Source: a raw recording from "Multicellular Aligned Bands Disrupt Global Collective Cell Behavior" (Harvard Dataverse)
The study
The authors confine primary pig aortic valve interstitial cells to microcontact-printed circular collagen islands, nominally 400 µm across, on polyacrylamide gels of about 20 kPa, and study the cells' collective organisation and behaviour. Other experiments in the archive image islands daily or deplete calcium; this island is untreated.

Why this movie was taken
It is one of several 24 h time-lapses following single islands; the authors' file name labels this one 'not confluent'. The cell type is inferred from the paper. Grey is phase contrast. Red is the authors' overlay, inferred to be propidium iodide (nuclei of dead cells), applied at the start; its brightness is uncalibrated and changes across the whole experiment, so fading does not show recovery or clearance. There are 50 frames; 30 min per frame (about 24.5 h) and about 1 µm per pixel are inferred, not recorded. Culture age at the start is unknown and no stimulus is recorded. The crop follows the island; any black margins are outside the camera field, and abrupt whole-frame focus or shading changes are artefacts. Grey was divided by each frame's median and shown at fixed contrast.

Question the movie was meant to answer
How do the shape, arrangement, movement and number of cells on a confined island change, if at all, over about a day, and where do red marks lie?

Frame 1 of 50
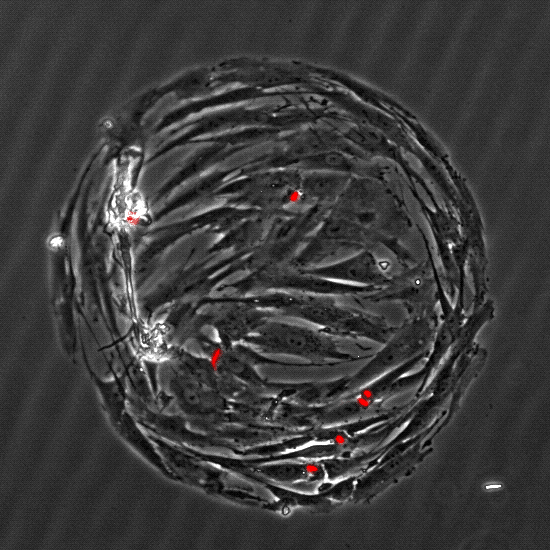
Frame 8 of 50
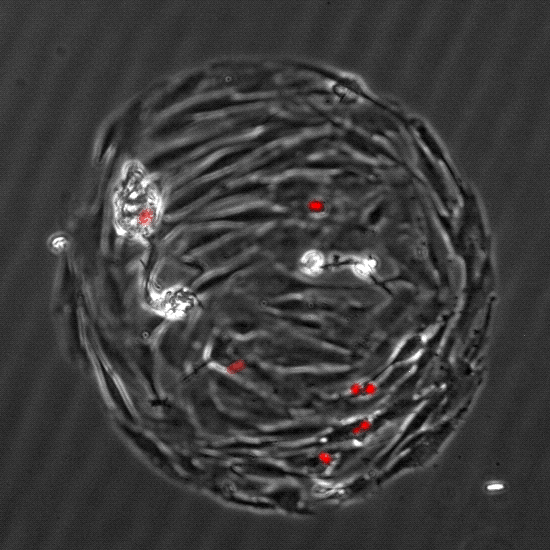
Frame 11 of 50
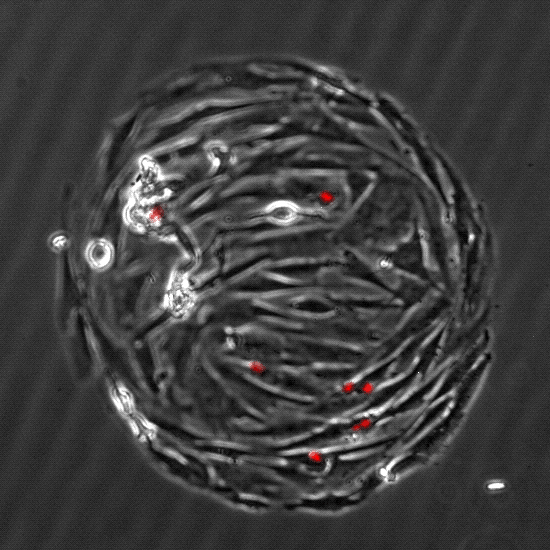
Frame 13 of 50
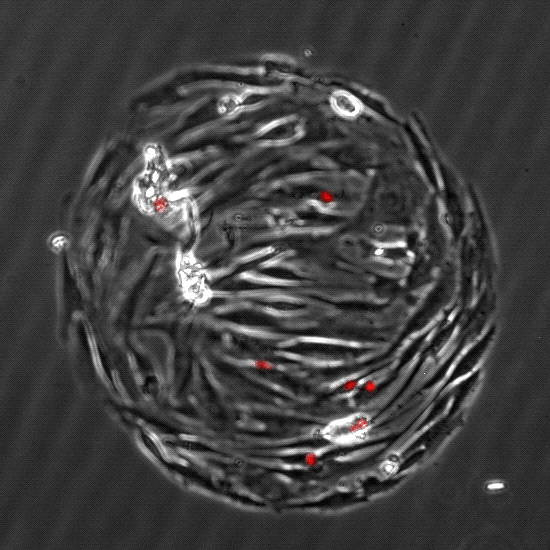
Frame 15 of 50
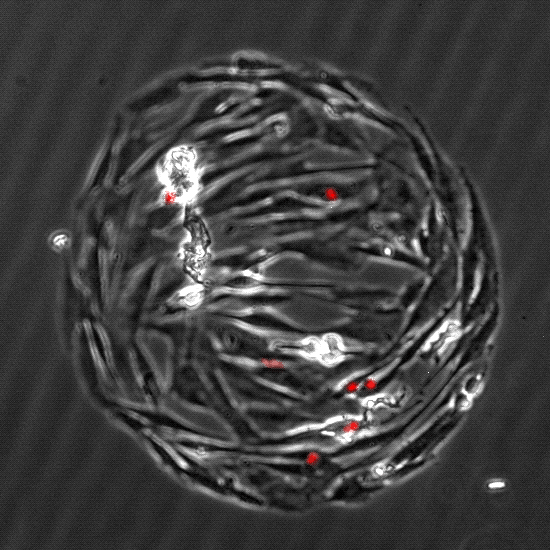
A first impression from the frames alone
Upper-interior material moves back and forth along the alignment axis, with a reversal near mid-movie. Read by eye, the upper-interior death site moves about 40 µm away from the clump flank by frame 20. It then lies about 20-25 µm back toward that flank by frames 31-35, and moves outward again by frames 42-50. The clump likewise moves away from its flank until about frames 24-27, then returns by about frame 38, but it barely follows the last outward move. Fixed debris outside the island shifts only a few micrometres, and in one direction, so stage drift cannot explain the reversal. The notes treat these as separate local movements. A shared reversal would suggest that cells along the axis move as a band and switch direction, perhaps as a slow collective oscillation. The signal is lost in frames 21-25 and focus changes near the reversal, so identity across that interval is inferred.

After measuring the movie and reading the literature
Dead-cell debris drifts out, back, then out
On one island of pig heart-valve cells, a dead-cell remnant and a clump beside it drift along the cells' long axis and turn back at different times; about a third of the places sampled in the surrounding band also turn back, but no repeating or island-wide oscillation is seen.

The tests that limit this claim come first. Individual nuclei were not tracked, no movie lasts longer than a day, and the paper could not be opened. Cells next to the remnant do not follow its last outward leg.

The movements themselves are real. The dead-cell remnant travels 48.5 px right by frame 20, is back at +15 px by frame 32 and reaches +40 px by frame 50, corrected with a fixed object outside the island. The clump moves about 115-120 px right until frames 23-27 and is back by about 45-55 px at frame 33, splitting and re-merging on the way. Drift is about 8 px. A granular body can be followed through most of the red-free gap and is already returning before the focus step. The last leg is less secure.

Do the two belong to one band that switches? The remnant turns between frames 20 and 26; the clump stays out until about 27. With both masked, 24 of 64 overlapping sample loci in y 180-256 go right and then left, 0 go left and then right, and 28 keep their direction; in the lower interior the turns are 15 and 13 of 86. The band mean is +24±7 px and then -12.5±7 px. A partly shared local turn is therefore there, perhaps involving only a few cells, but it is incomplete and out of step with the clump.

Nothing oscillates: no strip or mark repeats a cycle in four movies. Single turns are not special to this island. Strips passing the block-shuffled null number 1 of 9 here and 2, 1 and 1 of 9 in the sisters, including a 15.5 px turn at frame 20 in 11-1. Among 8 long-followed red marks in two sisters, 1 reverses by 15 px or more, so this remnant's turn of about 33 px is large for the set.

The best account is debris carried by spindle cells that glide both ways and reverse singly or in small neighbouring groups. The carrier and the cause are inferred; two cells rounded or dividing nearby at frames 21-22 are one untested coincidence.

The projection and display could not produce the movement, since a fixed object is tracked in the same frames; window averaging does blur neighbouring cells together and could make a few long cells look like a band. The nearest paper opened is PMC9120158, with antiparallel streams and spontaneous reversal in endothelium. What is left as new is one band's loose turn on one island. Tracking nuclei over 48-72 h would decide.

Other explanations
1. One transient collective turn of a band about 75 µm wide (about 33%). For: 24 of 64 loci turn right-to-left and 0 the other way; rows 180-250 all change sign; strip p 0.02 and 0.06, and bar-corrected strip p<0.005 with a 30.6 px turn, though that strip includes the remnant. Against: the lag, 28 of 64 loci unchanged, neighbours not following the last leg, no multiple-testing correction, and strips elsewhere pass at similar rates.
2. Slow oscillation (about 3%). Against: no strip or mark shows repeated cycles in 4 of 4 movies. A period near a day cannot be excluded in 24.5 h.
3. Drift, focus or cropping (about 2%). Against: the fixed bar moves about 8 px; the remnant is already moving back before the focus step at 25/26.
4. Different material after the red-free gap (about 2% for frames 20-32; open for the last leg).
5. Divisions pushing the remnant: two cells near it are rounded or dividing at frames 21-22. This is a possible trigger within 1 or the main reading; one coincidence, not tested.

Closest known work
Nearest: PMC9120158 (passages opened). Endothelial monolayers on microgrooves form antiparallel streams 100-150 µm wide, positions relatively constant in time, and cells can spontaneously reverse without turning the body. Same: axial, bidirectional motion and spontaneous reversal. Differs: endothelium, grooves, unconfined. What is left as new is at most one band's partly shared turn in spindle cells on a circular island.
PMC9232499 (passages opened): aligned spindle-like glioma cells move in equal and opposite directions. Differs: tumour tissue; the passages read do not address reversal in time.
PMC8478414 (passage opened): rat embryonic fibroblasts on circular patterns, radial alignment at near-zero velocity; no reversal in the passage.
PMC7075903 (abstract only): persistent uncoordinated motility plus sheet elasticity gives correlated swirls in epithelial monolayers.

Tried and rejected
A first dot tracker failed, replaced by thresholded centroids. Unmasked strip flow gave turns of 26-27 px here, and 27 and 23 px in 6-1 and 11-1; the clump contributed here, so masked values are used. A plain time shuffle was replaced by a block shuffle. Half-strips in a check also showed a turn of the opposite sign at y 138 on the right (40 px, frame 17, p 0.02). Part of that output was truncated and redone in a check. Controls: window matching recovers the remnant's total (54 against 51 px) but not single steps (correlation 0.39), and overstates the bar (12 against 7.5 px). Could not be run: hand tracking of nuclei, movies longer than a day, reading the paper.

